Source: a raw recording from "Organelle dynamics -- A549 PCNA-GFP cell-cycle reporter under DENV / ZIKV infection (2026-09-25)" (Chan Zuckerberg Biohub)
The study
A collection of live 3D recordings of A549 human lung adenocarcinoma cells endogenously tagged with PCNA-GFP, left uninfected (well C2) or given dengue (C3) or Zika virus (C4) at MOI 5, 33 fields per condition, 70,000 cells seeded per well, on the mantis label-free and light-sheet microscope. It pairs a cell-cycle reporter with label-free images during infection.

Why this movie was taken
It is one of the 33 dengue fields, not chosen for what it shows, so it may be uneventful. Left: PCNA-GFP fluorescence (white), a reporter of DNA replication foci in S phase. Right: label-free phase of the same field, one plane. No channel reports which cells are infected. 91 frames, 30 min apart, 3 to 48 h after infection; virus was added before the first frame. 0.227 µm per pixel. Fluorescence is a projection that may not span the cells' whole depth, shown with fixed contrast and gamma 0.55; the brightest parts can saturate. Bleaching, drift and focus are uncorrected. Fields of one well can overlap, so they are not independent replicates.

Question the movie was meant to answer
How, if at all, do PCNA signal, cell division, cell shape and cell survival change over two days after exposure to dengue virus?

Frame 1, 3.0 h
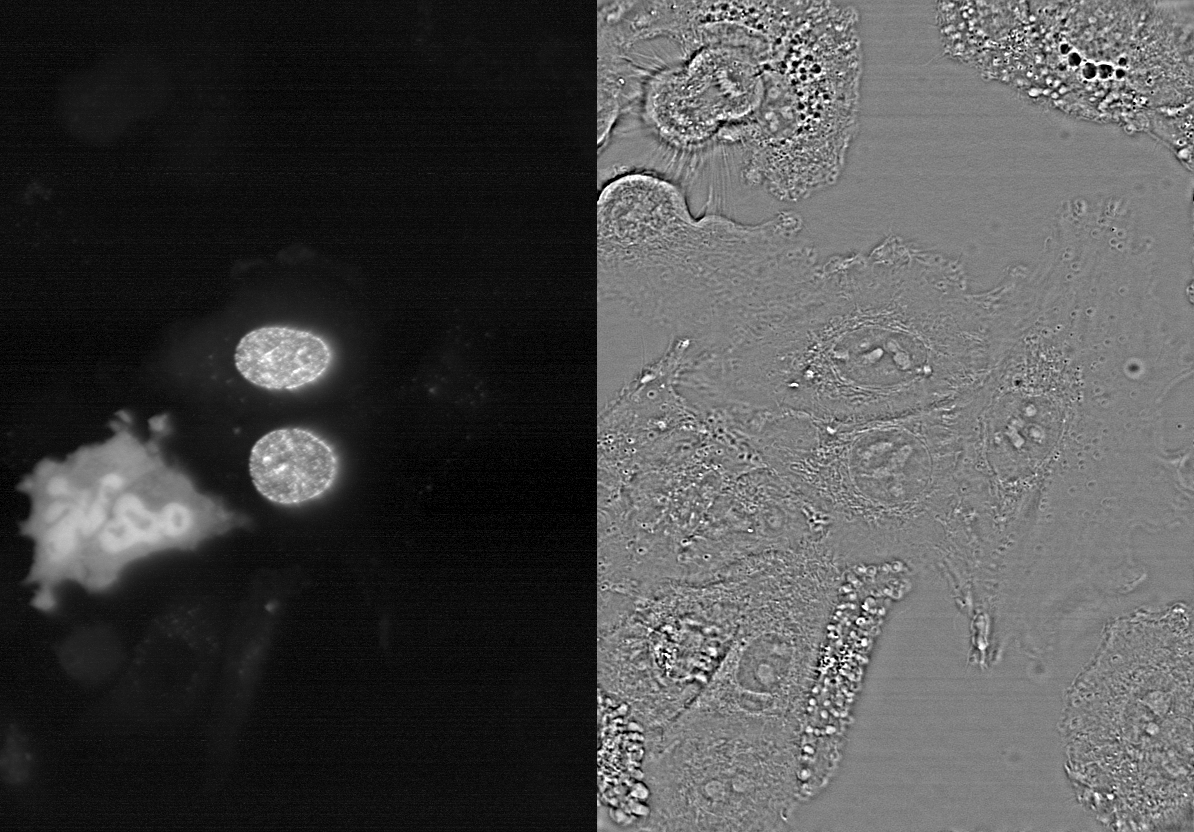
These are A549 lung carcinoma cells, which normally spread, crawl and divide roughly once a day. PCNA is the sliding clamp that tethers DNA polymerases: spread through the nucleus in G1 and G2, it gathers at replication sites in S phase. Dengue, by contrast, is an RNA virus that copies itself on ER membranes in the cytoplasm. The experiment asks whether exposure disturbs the host cycle, division or survival; at 3 h, incoming genomes have probably only begun to be translated.

Two neighbouring cells are replicating DNA: PCNA forms a fine meshwork of foci, with a rim at the nuclear edge and a few larger patches, suggesting early-to-mid S phase. Their similar patterns could mean they are sisters. Beside them, a PCNA-rich patch, either one cell or two abutting ones, holds strong PCNA-GFP throughout its cytoplasm and in two groups of lobed or ring-like bodies, probably misshapen nuclei left by faulty mitosis. Other cells have clear nuclei and nucleoli in phase but almost no GFP, so they probably express little or no tagged PCNA, and their cycle stage cannot be read.

A rounded, two-lobed cell anchored by retraction fibres appears to be dividing. Some cells are already packed with vesicles or droplets, including one narrow, retracted cell, probably too early to blame on the virus.

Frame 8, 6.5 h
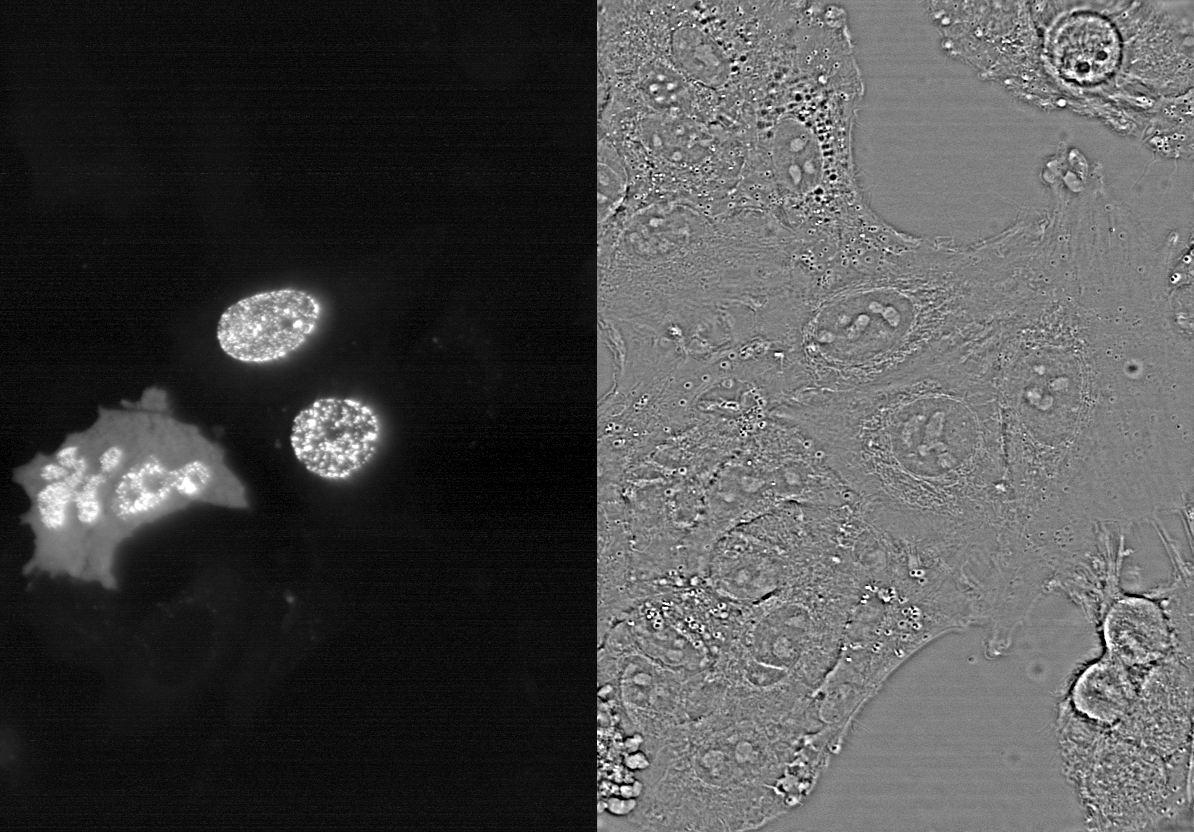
The cells go on replicating DNA and dividing, with no visible block in the first hours after dengue exposure. In the lower of the two replicating nuclei, PCNA condenses from a fine meshwork into coarse, separated clusters, as expected when replication moves from early, gene-rich DNA to later heterochromatin. The upper nucleus keeps finer foci, so it lags; if they are sisters, they are not in step.

The lobed, PCNA-rich nuclei enter S phase in two steps: one group gains foci by 4 h, the other stays smooth until 6 h and has foci at 6.5 h. Because nuclei sharing cytoplasm usually start together, this favours two abutting cells over a single one. The surrounding cytoplasm dims, perhaps as PCNA enters the nuclei.

The two-lobed cell has finished dividing and its daughters have flattened by 4 h, and a rounded neighbour splits at about 3.5 h. Another cell rounds at 6 h and is splitting at 6.5 h. The retracted, droplet-filled cell respreads, so it was not dying.

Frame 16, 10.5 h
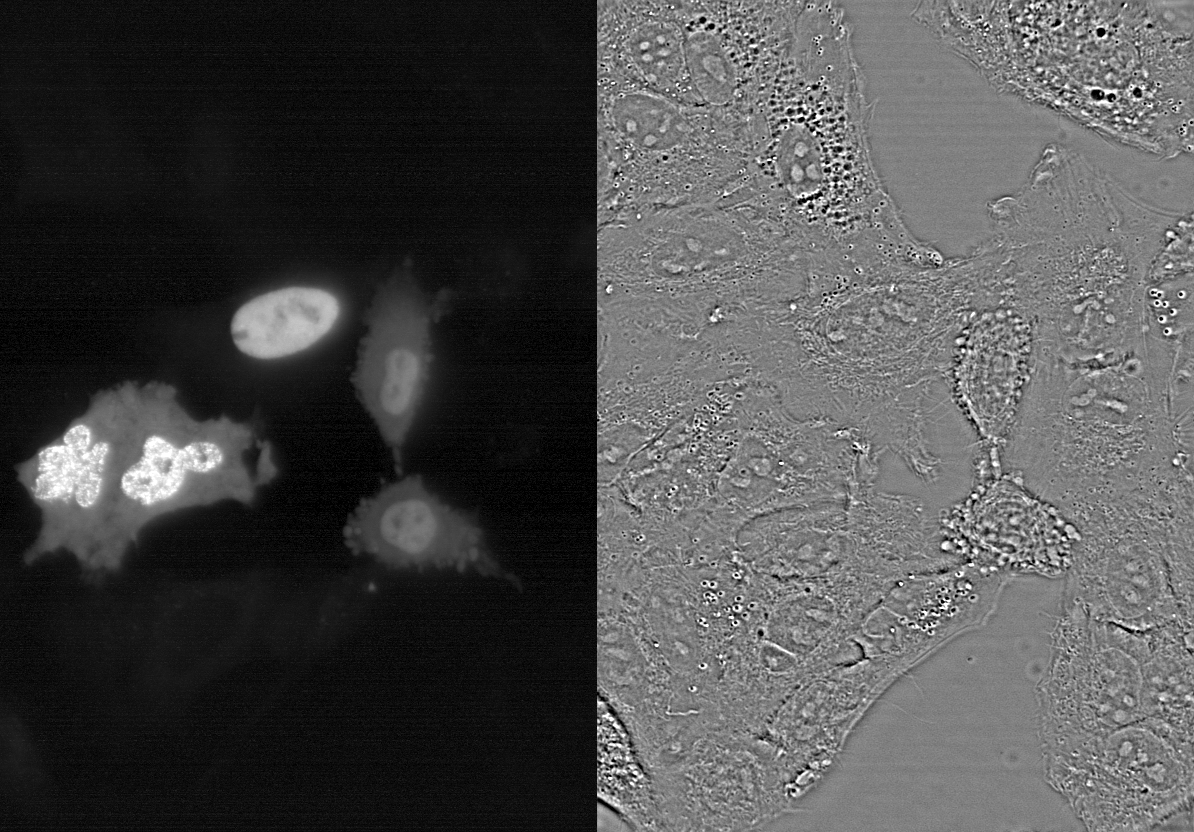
The two replicating cells finish S phase, and one divides: eight to ten hours of dengue exposure has not stopped DNA replication or mitosis here. In the lower nucleus, PCNA holds a few large late-replication foci at 7 h but is evenly spread by 7.5 h, excluded only from nucleoli, because the clamps unload once synthesis ends. After a short G2, the cell has split by 10 h, with PCNA filling both daughters since the nuclear envelope broke down. At 10.5 h they remain joined by a thin bridge while PCNA concentrates in their re-forming nuclei. Their blebbed surfaces probably reflect exit from mitosis rather than death. The upper nucleus makes the same switch between 8.5 and 9 h and stays in G2.

A nearly GFP-negative neighbour elongates at 8 h, divides by 8.5 h and leaves two flattened daughters, and a second dim cell is splitting into two at 8 h, so dim cells also cycle. Both lobed nuclear groups remain in S phase, now with brighter, denser foci.

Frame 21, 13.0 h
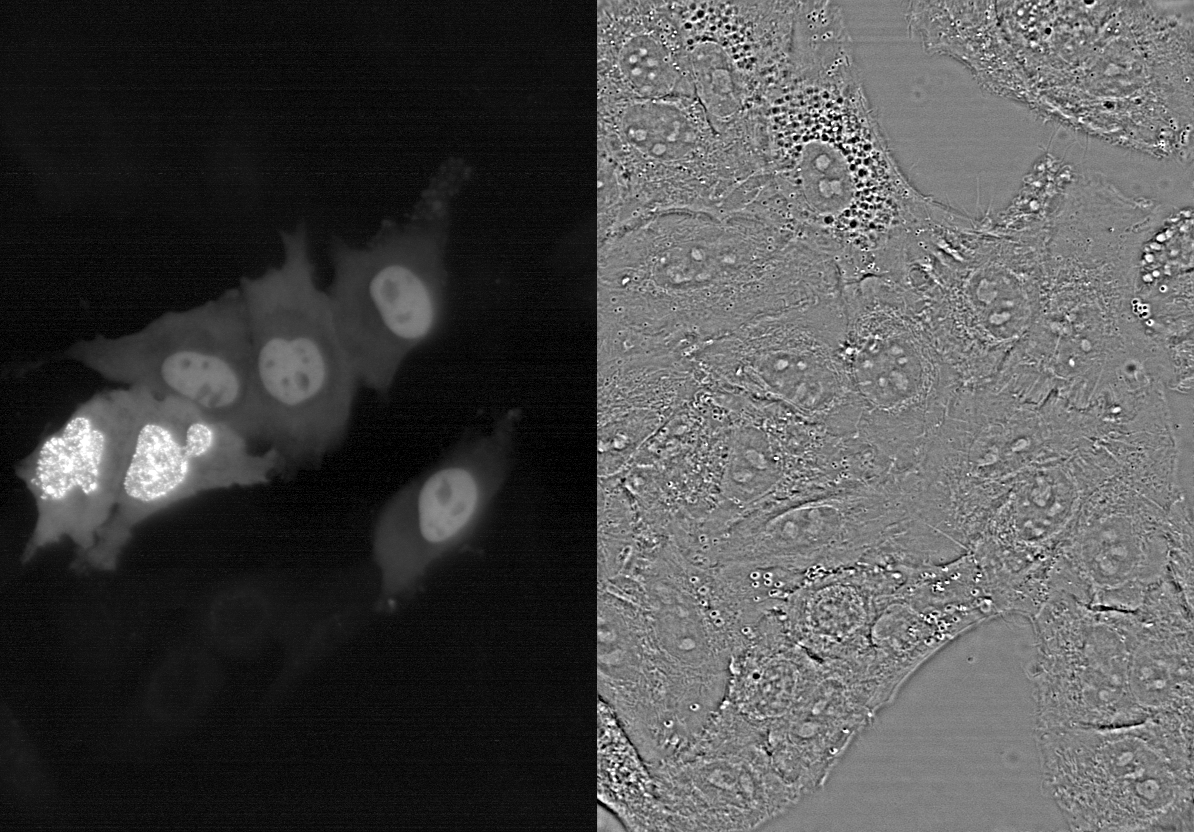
The second S-phase cell now completes its cycle, so both replicating cells first seen at 3 h have divided despite dengue exposure. Its PCNA fills an intact nucleus at 10.5 h. By 11 h the envelope has broken down: PCNA spreads through a rounded cell held by retraction fibres, leaving a faint darker band that is probably the chromosome plate. The drop in nuclear brightness therefore reflects dilution into the whole cell at least in part. The cell's total projected signal also falls by roughly half, as it fell by about 40% when the first cell rounded, probably because a taller, rounded cell extends beyond the projected depth; the movie cannot exclude some loss of protein. Two blebbing daughters exist by 11.5 h, then reimport PCNA, expand their nuclei and spread. From the end of visible foci, both cells took about two hours to reach mitosis.

The earlier sisters' bridge stretches, and by 12 h only a stub remains, so they have probably separated. Their blebs subside as they spread, supporting mitotic exit rather than death. A dim cell also rounds, divides by 12 h and leaves flattened daughters.

Both lobed nuclear groups keep dense PCNA foci, so they are still replicating.

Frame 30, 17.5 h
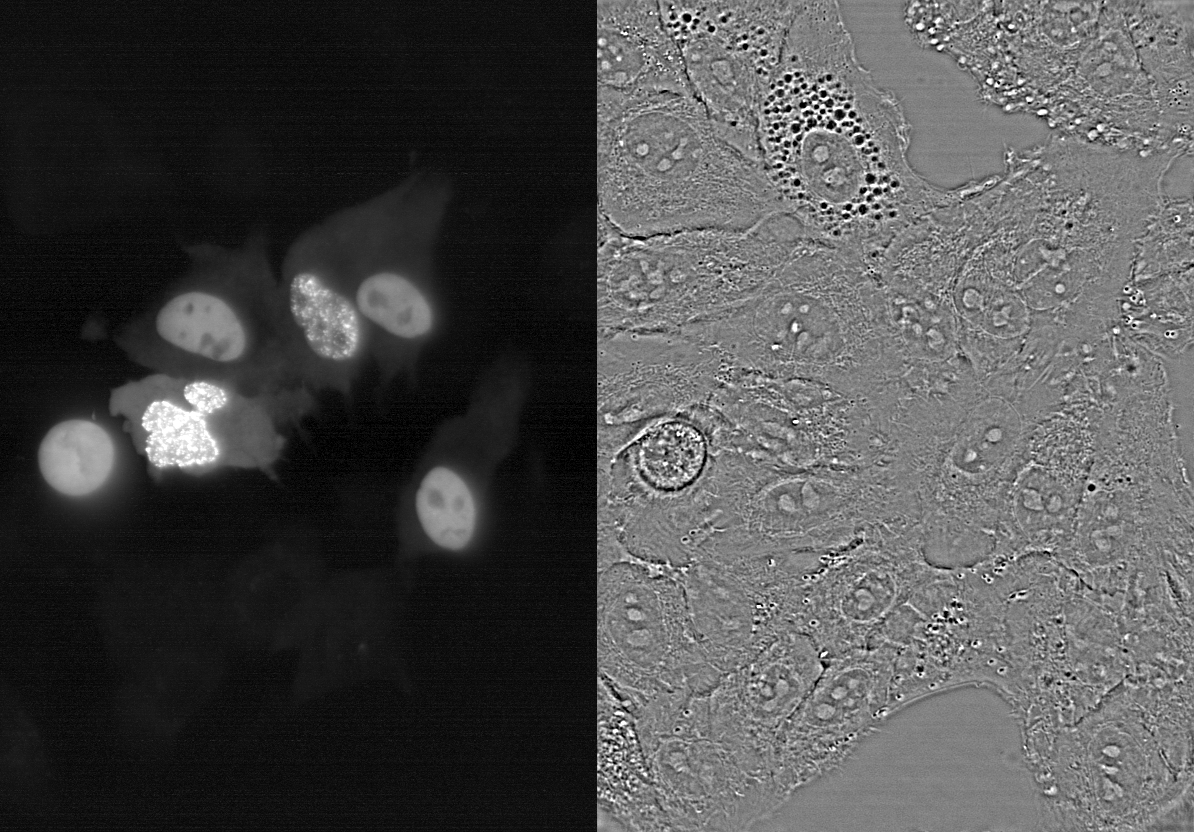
The PCNA-rich cells prove to be two separate cells: one finishes replication and rounds up, probably into mitosis, while its neighbour is still copying DNA. In the first, foci coarsen into separated late-replication clusters by 15 to 16 h, about 12 h after they appeared. By 17 h PCNA is smooth within the lobed nucleus, and by 17.5 h it fills a smooth, spherical cell around a faint darker region, probably chromosomes. That G2 lasted at most about 1.5 h. Entry looks normal, but the lobed nucleus makes faulty segregation a risk, and death is not excluded until it divides.

Of the four daughters born at 10 to 11.5 h, one from the later division has begun a new S phase: its even PCNA collects into foci by 17 h, sharper at 17.5 h, after a G1 of about 6 h. The other three, including its sister, keep smooth nuclei and are probably still in G1. So dengue exposure has not stopped daughters from re-entering the cycle here.

The droplet-laden cell now holds larger droplets, perhaps by fusion or growth, though focus could contribute.

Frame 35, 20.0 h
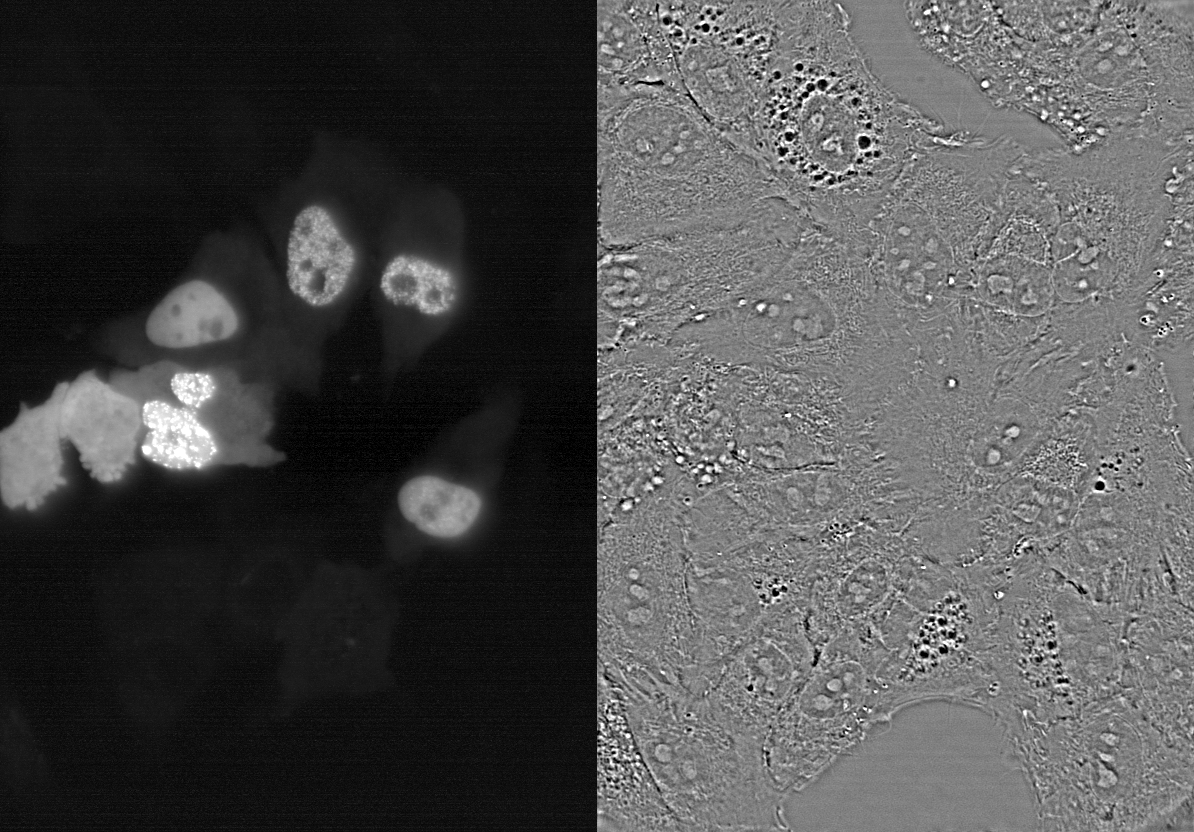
The PCNA-rich cell completes mitosis, so its rounding at 17.5 h was division, not death. By 18 h two blebbing daughters have formed, and by 18.5 h they are spreading with ruffled edges. Unlike earlier daughters, they still hold PCNA throughout the cytoplasm at 20 h, with at most a slight excess over the nucleus. Nuclear import may be slow or saturated by their abundant PCNA, or the new envelopes may be faulty; compressed contrast could hide modest import.

Two more of the earlier daughters enter S phase, and they are sisters, born at the first of the two divisions: both show clear PCNA foci at 18.5 h, some 8.5 h after birth. They then part ways. One, now lying beside the daughter that started at 17 h, keeps strong foci, while in the other the foci fade by 19.5 h to a faint mottle, so replication there may have been curtailed almost as it began. The fourth nucleus, sister of the 17 h starter, stays smooth, so that pair is out of step.

The remaining lobed cell keeps bright foci, now at least 13.5 h into S phase. Extra DNA or replication stress could prolong synthesis; dengue cannot be singled out.

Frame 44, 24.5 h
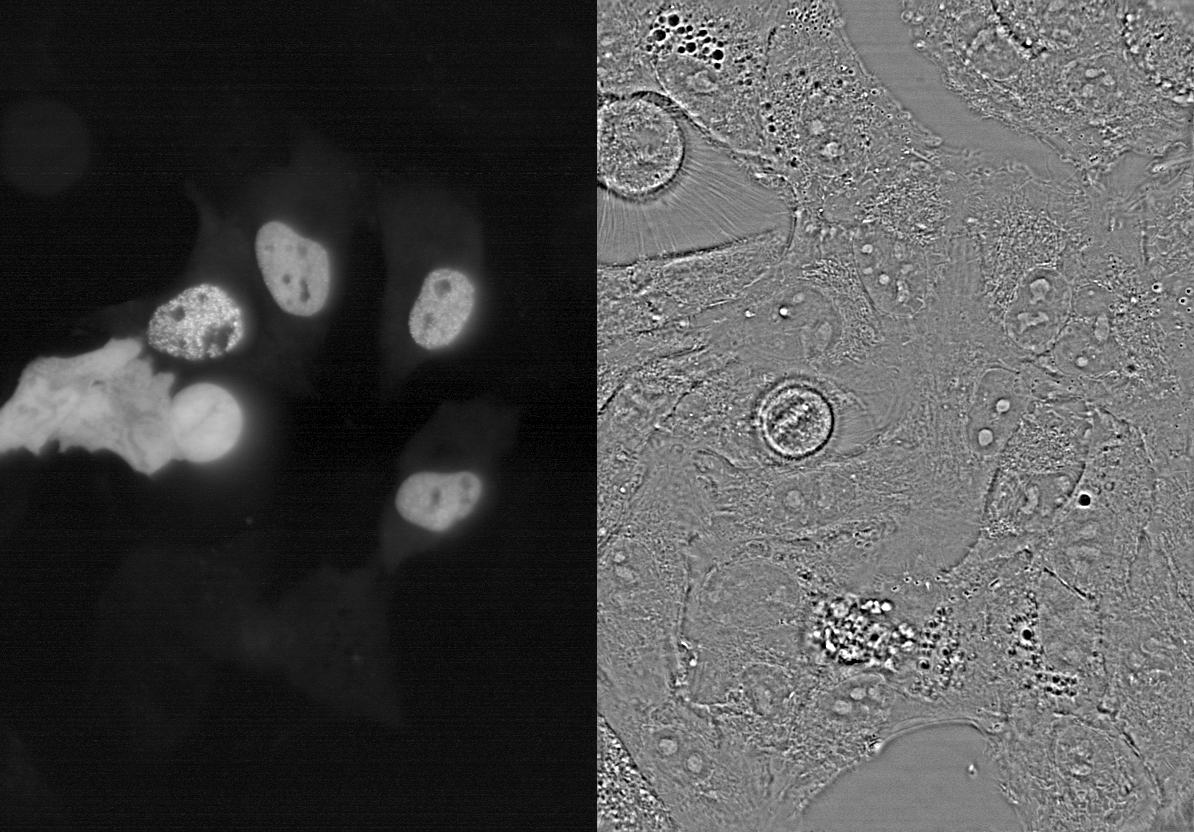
The lobed, PCNA-rich cell finally completes a very long S phase and enters mitosis, so its replication was slow rather than permanently blocked. Its foci are large and few by 22 h and gone by 23 h, about 16 h after they appeared. By 24.5 h the cell is a sphere with PCNA throughout and a central bar in phase, probably the chromosomes. Its neighbour's daughters have flattened into a sheet and, 6.5 h after division, show only faint, ribbon-like outlines of lobed nuclei barely brighter than the cytoplasm, so PCNA import is very slow or partly defective.

The smooth daughter nucleus beside them gains foci between 21.5 and 22 h, so all four daughters have now shown an S-phase pattern. The two strong earlier starters lose theirs, one by about 23.5 h, the other mostly by 24.5 h, after only some 6 h and without the coarse late foci their mothers displayed. They may be reaching G2, or may have stopped replicating before finishing.

A GFP-dim cell divides at 23.5 h, its two chromosome plates well separated, and another rounds on retraction fibres at 24.5 h, probably for mitosis. Elsewhere a shrunken, vesicle-packed body appears by 24 h, possibly this field's first death, but dengue cannot be singled out.

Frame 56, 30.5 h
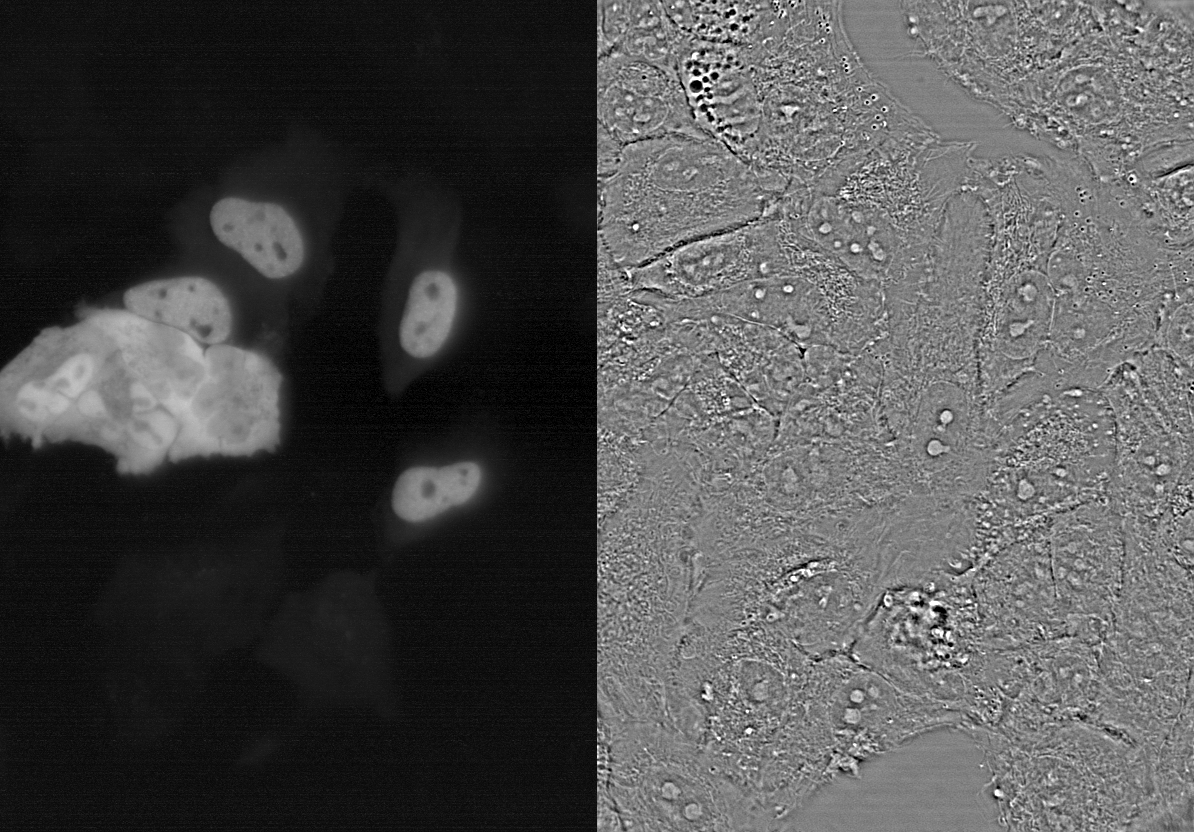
The abundant-PCNA lineage is dividing and then slowly rebuilding its nuclei, while its dimmer neighbours lose their replication foci but stay in interphase. The spherical cell has split by 25 to 25.5 h, and its two daughters spread side by side. At 30.5 h neither has a PCNA-rich nucleus. In the older pair, however, the faint lobes sharpen from about 25.5 h and are bright by 30.5 h, some 12 h after division. This weakens the case for a lasting import or envelope defect and favours slow accumulation, though the lobes suggest imperfect nuclear re-formation.

The last replicating daughter loses its foci by about 26 h, after only 4 h. All four nuclei are then nearly smooth and undivided, one for about 7 h, against roughly 2 h in their mothers. They skipped the coarse late pattern, and in three of them nuclear PCNA signal is only about half that of their mothers before mitosis, little above newborn level. In uninfected fields, daughters kept foci for 10 h or more, passed through late clusters and divided within about 2 to 4 h. So these cells may have stopped within S phase rather than in G2; dengue, replication damage or light stress could cause it.

The dim round cell reflattens, and a droplet-laden cell rounds at 25.5 h and has probably split by 26 h. The vesicle-packed body compacts into a sphere, then collapses by 29.5 h, strengthening the case for death.

